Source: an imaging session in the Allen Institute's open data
# Noradrenaline axons keep pulsing in motor cortex after the mouse gives up

For ten minutes a mouse earned water with the activity of one neuron in its motor cortex. Then it stopped. The neuron, which had been bursting about 16 times a minute, went 74 seconds without a burst. The noradrenaline axons running past it carried on, pulsing about 24 times a minute, just as often as before. While the mouse worked, those pulses and the neuron's bursts had tended to come together. Now the pulses came without them.

In this session the noradrenaline input and a small group of motor cortical neurons rose together as the animal went for water. They parted when the animal quit. All the measurements come from 13 minutes in one mouse. Other people's results are attributed, and guesses are marked.

## The circuit and the task

The locus coeruleus is a small brainstem nucleus that supplies the cortex with noradrenaline. Its axons are known to track arousal and movement, and to be coordinated over millimetres of cortex (Collins et al., 2023, eLife). Because they reach so many cells, they are a candidate for telling a circuit when to act or when to learn.

In this 16-week-old female, noradrenergic neurons carried a green calcium indicator targeted to their axons (jGCaMP8s), and cortical neurons carried a red one (jRGECO1a). Both were imaged 19 times a second in a patch of primary motor cortex 0.56 mm across. The depth was not recorded; the task is normally run in layer 2/3. The field held 83 neurons with clear activity. Their signals are given as ΔF/F, where 1 is a doubling of resting brightness.

One cell, the conditioned neuron, controlled a water spout. Each trial began with the spout withdrawing and a tone sounding. The neuron's activity then drove the spout back, and the mouse could drink if it arrived within ten seconds. The tongue could touch it somewhat earlier, and only such contacts count as licks. The cell chosen is normally a busy one with little response to the trial's start. Mice typically learn to raise its activity within minutes, with little change in most of its neighbours (Daie et al., 2026, bioRxiv).

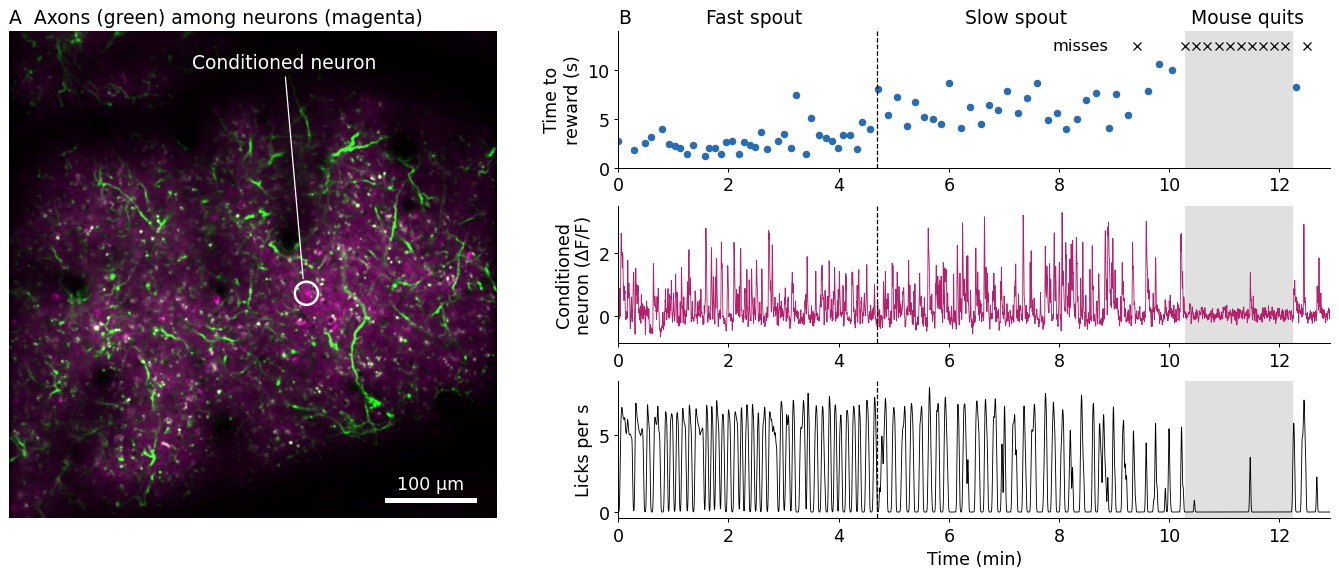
This mouse succeeded from the outset, winning the first 64 trials. From trial 38 the spout was made 2.8 times less sensitive to the neuron, and the median time to reward rose from 2.5 to 5.7 s. The mouse faltered on trial 65, won three more, and then missed ten in a row. During 117 s of that run (grey) it licked only six times, although the neuron's resting flicker probably still edged the spout within reach late in each trial. It ended with 68 rewards in 80 trials. Below, "working" means trials 2 to 64 and "quit" means the grey period.

Single axons were dim, so the axon signal pools about 60 in-focus segments. A diffuse green glow, presumably from axons out of focus, followed the same course (correlation 0.74) and shows single events more clearly. Inert fluorescent specks in the same tissue serve as a control for movement and optical artefacts. The red haze of fine processes between cell bodies, the neuropil, reports cortical activity in bulk.

## 1. The axons rise and fall together every few seconds

The noradrenaline input was never still. It swung continuously, about as far below its average as above, and "pulses" here means the larger crests. The glow showed 307 of them, or 24 a minute, where noise alone would give about seven a minute. Crests came in all sizes, so the count depends on where the line is drawn. A typical pulse lasted 0.8 s at half height. The median interval was 2.2 s, with half the intervals between 1.6 and 2.9 s, so there was no fixed rhythm. Four pulses in five came at times other than the start of a trial.

At those pulses the in-focus axons of the working mouse brightened by 22%, and the specks by less than 2%. Brain movement accounted for only 2 to 4% of the axons' fluctuations, and very little red light leaked into the green signal.

The pulses covered the whole field. Of 60 segments, 42 followed the glow reliably and none opposed it. Axons in opposite halves of the field, about 270 µm apart, were as alike as axons in the same half (correlations of 0.32 and 0.31, both held down by noise). At this scale, every cortical neuron probably receives much the same message.

The likely source is synchronous firing in the locus coeruleus. However, the segments may be branches of only a few parent cells, and faint private signals would have been missed.

## 2. A trial opens with a pulse, and later with a pulse and a pause

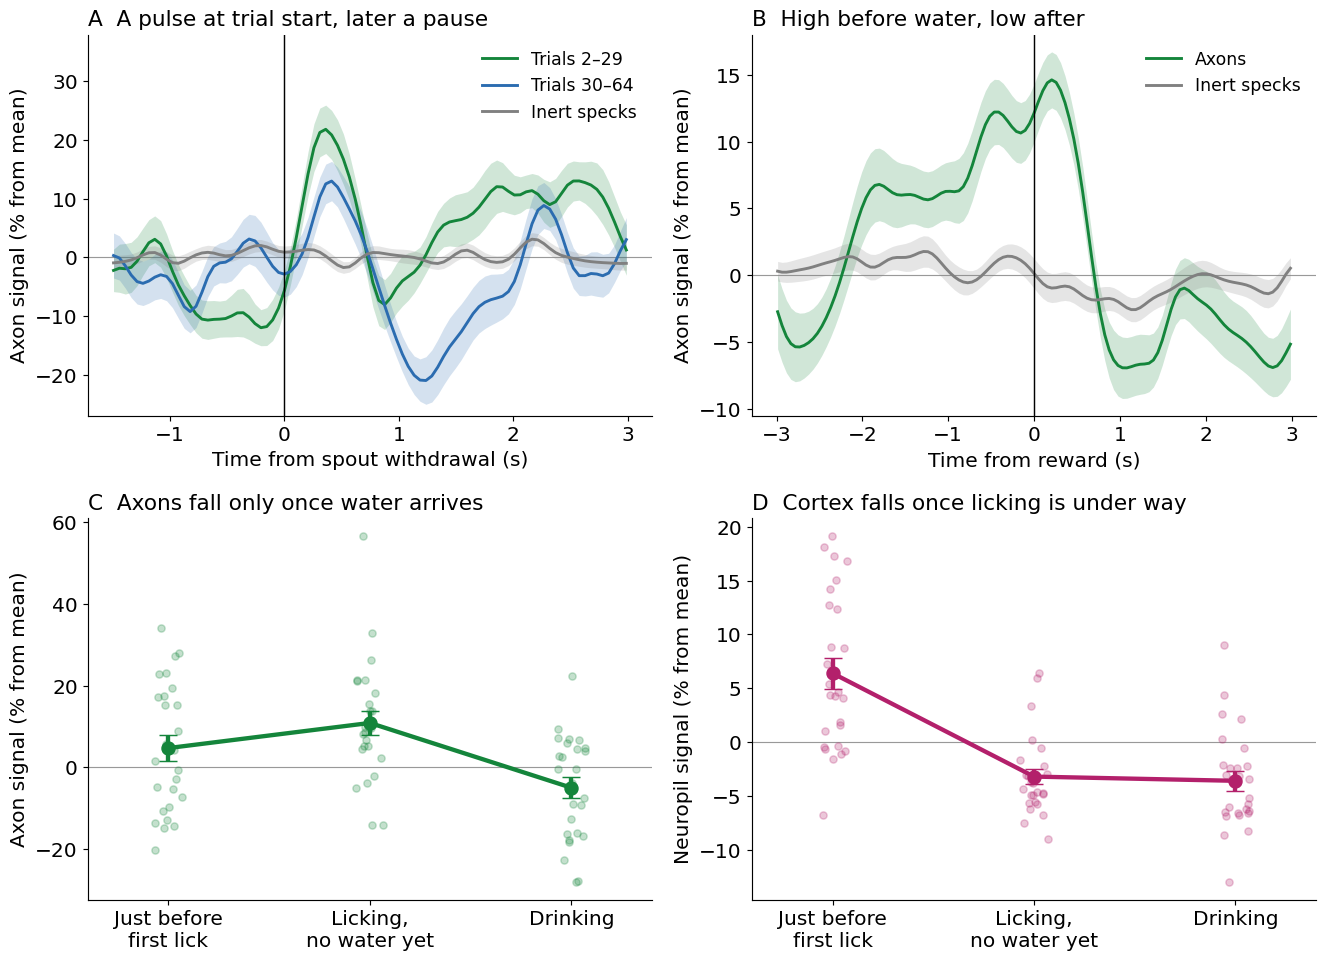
The axons answered the start of a trial with a 23% rise from the level just before, peaking about 0.35 s after the spout began to withdraw (panel A; bands are standard errors). A large pulse occurred at that moment on 50 of 80 trials, against about 13 expected by chance. The tone came 0.18 s after the withdrawal, so either could be the trigger.

Cortical cell bodies largely ignored the same event. Only 2 of the 83 were reliably excited, and the conditioned neuron was not one of them. A pulse of noradrenaline input therefore does not by itself make these cells fire visibly.

What followed the pulse changed during the session. Up to trial 29 the axons returned to their average level and soon climbed again. From trial 30 they fell to 18 ± 3% below average, between 0.9 and 1.5 s into the trial. This dividing line was chosen by eye, but the pause was plain before the spout was slowed, so slowing did not start it. Trials were already lengthening: the first lick came 1.6 s after the tone in the early trials and 2.5 s after it in trials 30 to 37.

Locus coeruleus neurons are known to inhibit themselves after a burst through α2 receptors (modelled by Baral et al., 2022, Brain Sciences). Early in the session, an immediate attempt to get water may have filled in that trough. Two observations do not fit so simple an account. Once the slow trend is allowed for, deeper pauses did not go with later licks. And the pause seemed to vanish after the mouse quit (0 ± 7%, in only nine trials). One guess is that the pause belongs to active waiting.

## 3. The axons rise during pursuit and fall when water comes

The axon signal climbed as the spout approached, to 10% above average in the last second before reward. More than half of that rise went with the conditioned neuron's activity, which by design precedes water. About a second after reward the signal was 5% below average (panel B). It fell on 48 of 63 trials, and by a similar amount early and late in the working period. The specks dimmed too, by 2.4%, so a small part of the 15-point drop may be optical.

Licking does not explain the fall. On 26 trials the mouse licked the approaching spout for more than a second before any water came. The axons stayed 11% above average during this dry licking and fell to 5% below only during drinking (panel C). The neuropil behaved differently (panel D). It was 6% above average just before the first lick, had dropped to 3% below during dry licking, and changed no further with water. So the bulk of the cortex seemed to mark the launch of the action, whereas the axons stayed up until the goal was reached.

The axons gave little sign of evaluating the outcome. Water added no reliable burst to the ramp (2 ± 3%), although the glow hinted at a small one while the spout was fast. The response to water did not grow with the length of the wait. The axons' level at reward did not predict the conditioned neuron's activity on the next trial (correlation 0.02).

Locus coeruleus cell bodies are likewise excited during approach to food and suppressed during eating (Sciolino et al., 2022, Science Advances). This session shows a similar pattern arriving in motor cortex. Drinking may be what switches it off, although the spout also stops moving at about that moment. Cortex-projecting locus coeruleus neurons can also signal errors in reward prediction (Su et al., 2026, Nature). Their absence here is no contradiction, since an approaching spout made water almost certain.

## 4. The conditioned neuron fires with a small group that follows the axons

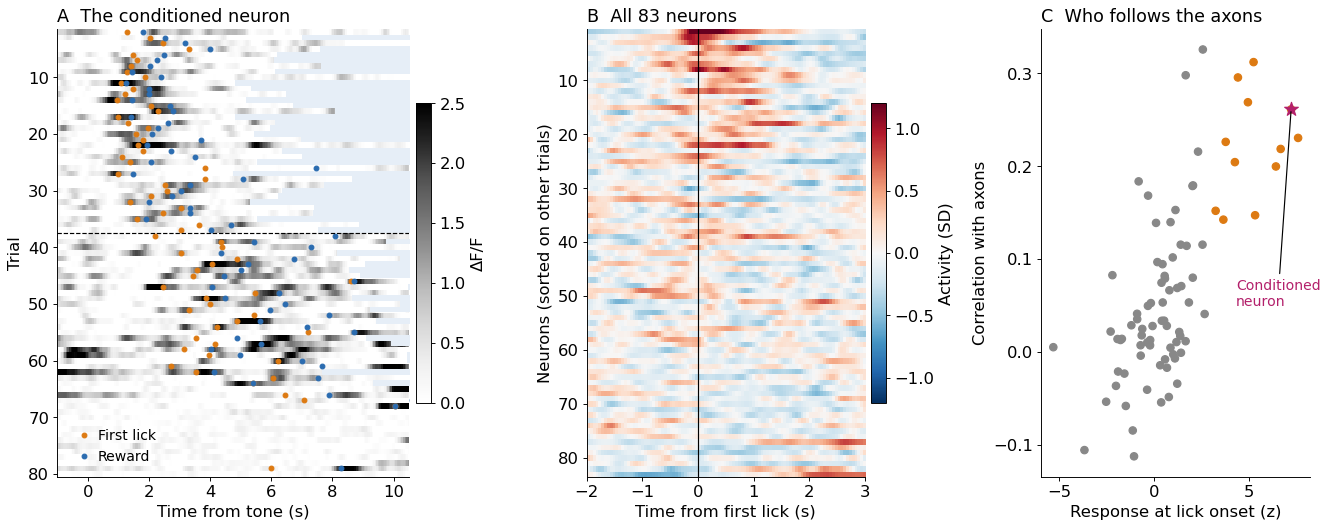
The conditioned neuron fired in bursts lasting about 0.6 s and reaching a median of 1.6 ΔF/F. It burst about twice as often during the task as in a short rest period beforehand. Its bursts and the first lick came later and later together (panel A; the dashed line marks the slower spout, and pale blue covers the following trial). On 40 of 63 trials a burst began between 0.75 s before and 0.25 s after the first lick. Nearly all of this timing is built into the task, because a burst brings the spout within reach. The spout's travel alone would give about 36 such trials.

The cell did not simply count licks. Its activity was 1.0 ΔF/F at first contact and 0.3 a second or two into drinking, when the tongue was still working at six licks a second.

Nor did it fire alone. Twelve of the 83 neurons, including the conditioned one, became more active at lick onset (panel B). The other neurons together predicted 36% of the conditioned neuron's fluctuations in held-out stretches of the session. Cells more than 50 µm away, too distant to share its light, still predicted 27%. Its partners inherit much of their timing from this link, but not all. They rose about 40% more at lick onset than the spout's travel would explain, and the neuropil nearly twice as much.

The lick-onset cells were also among the closest followers of the axons (orange in panel C). Their median correlation with the axon signal was 0.20, against 0.03 for the rest. With trial events, licking and brain movement accounted for, it was still 0.16 against 0.04. The shared input thus went with activity in a select group of cells.

Other cells were suppressed. Two dropped at lick onset, and about ten fell below their average during drinking, while only a few rose. These counts depend on how much of the surrounding neuropil is discounted: with less, 19 cells rise at lick onset and 19 fall during drinking.

One guess is that the mouse drove the spout with an existing pattern for starting a movement, one that also engages the locus coeruleus. Only tongue contacts were available, so movements of the jaw, forelimbs or body could not be checked.

## 5. Cortical activity is sparse and has little spatial order

The median neuron produced 0.85 detectable calcium events a minute. A typical event reached 0.9 ΔF/F and lasted 0.9 s. The busiest eight cells supplied 38% of all events, and the conditioned neuron, probably chosen for its liveliness, was the busiest of all. These figures describe bursts in cells active enough to be found. Single spikes and silent cells are missed.

Neighbours were hardly more alike than distant cells. The average correlation was 0.03 for pairs 20 to 50 µm apart and 0.02 for pairs more than 300 µm apart, with no reliable trend. The conditioned neuron may be a local exception: three of its four strongest partners lay within 50 µm, although the other was 167 µm away.

A widely shared input therefore meets an intermingled, mostly quiet population. Which cells join a pulse probably depends on their other synaptic inputs, and little on where they sit.

## 6. With a slower spout the neuron fired later, but no harder when it counted

Slowing the spout invited the circuit to produce more activity during the approach. In the 27 working trials that followed, it did not. The conditioned neuron averaged 0.45 ΔF/F during the approach before the change and 0.35 after it, a difference within trial-to-trial scatter. In the last second of the approach it gave 0.75 before and 0.78 after.

Its timing changed. Activity between 1 and 2.5 s after the tone fell from 0.63 to 0.15, continuing a decline that had already begun. Activity in the few seconds after reward, when the mouse was mostly drinking and the cell could earn nothing, rose from 0.09 to 0.41. The rest of the circuit also became busier. Other neurons went from 1.2 to 1.7 events a minute, with 56 cells increasing and 24 decreasing.

This differs from the selective growth that Daie and colleagues report on average, although they too saw more activity after reward. A plausible reason is that the old level of activity still won every trial, so there was little pressure to change. The extra activity may reflect restlessness. Since the slow trials were also the later ones, the effects of difficulty, fatigue and fading thirst cannot be separated.

## 7. When the mouse quits, the pulses stay and the bursts go

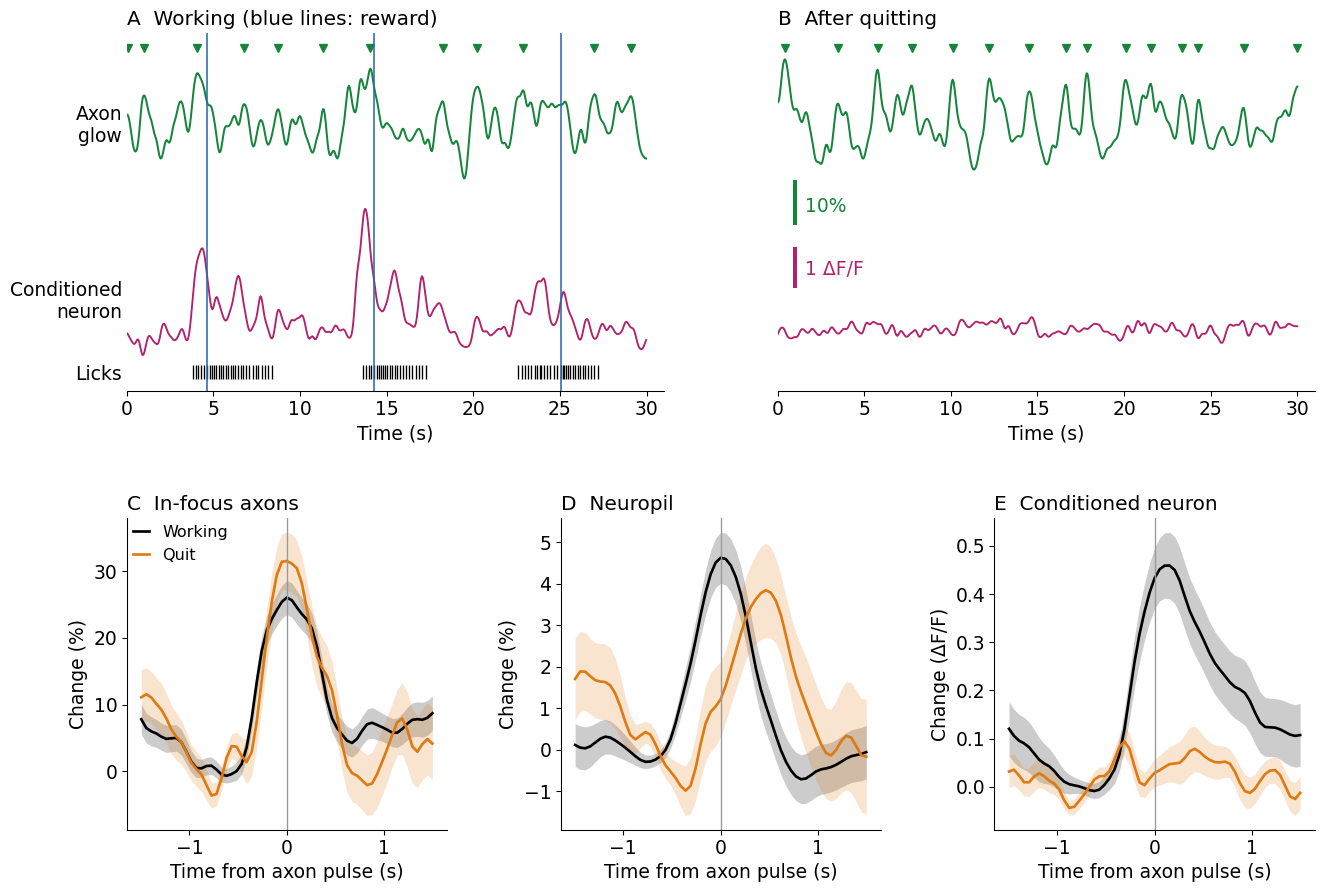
The conditioned neuron slowed from 16 bursts a minute to about six while the mouse faltered, and to one after it quit (panels A and B; triangles mark axon pulses). Other neurons halved their event rate, from 1.4 to 0.7 a minute. The axons kept their rate of 24 pulses a minute, and the pulses were about as large (panel C). The axons even went on answering the start of trials that the mouse ignored, with a rise of 26 ± 11% against 22 ± 4% during work.

The cortex's relation to the pulses changed in two ways. First, the conditioned neuron dropped out (panel E). During work it rose by 0.40 ΔF/F around a pulse, and burst with 29% of the pulses outside trial starts, against 16% by chance. After quitting it rose by 0.05, and burst with 1 of 41. The other lick-onset cells kept a much weaker response, 0.04 compared with 0.10.

Second, the neuropil still rose with the pulses, but later (panel D). During work, neuropil and axons moved together to within 0.05 s. After quitting, the neuropil trailed the axons by 0.3 s. That delay appeared in each third of the quit period and in none of 14 equally long working stretches. One guess is that two processes are at work. In the working animal, a command to move excites cortex and locus coeruleus at once. In the idle animal that command is absent, which uncovers a slower cortical response to arousal.

The axons were not wholly unchanged. Their slow background level was 8% above the session average while the mouse faltered, near average for the first half minute of quitting, and 11% below average afterwards. The specks stayed within 4%. So the background did sink, but it fell below average only about 30 s after the neuron had gone quiet. A withdrawal of noradrenaline input is unlikely to have started the quitting, though it might have helped sustain it.

The neuron had not simply drifted out of view. The field did shift by about 4 µm shortly before the quit period, and the cell's resting brightness fell by about 18%, which itself slowed the spout and may have added to the misses. But the first miss preceded the shift, and the cell later produced a full-sized burst of 3.1 ΔF/F. All eight of its late bursts fell within five seconds of the start of one of four brief returns to licking. Each time the licking began first. Satiety is a reasonable guess for why the mouse stopped, as its licks per reward had dwindled from about 16 to 10.

## What this suggests

In this patch of motor cortex, the noradrenaline input had three parts: a ceaseless shared rise and fall, a quick response to the start of a trial, and a rise during pursuit that ended with drinking. The first two outlasted the animal's interest in the task. The conditioned neuron's bursts depended on something else, perhaps the drive to start a movement.

Because the axons were high when the neuron's bursts brought water, noradrenaline was well timed to help strengthen the synapses responsible. This session gives no evidence that it did: the neuron's useful activity showed no lasting growth, and the axons did not predict its next attempt. Axonal calcium is also only a proxy for release, and the axons were never manipulated. The firmest conclusion, from one episode of quitting, is that these pulses are not sufficient to recruit the neuron or to keep the mouse working.

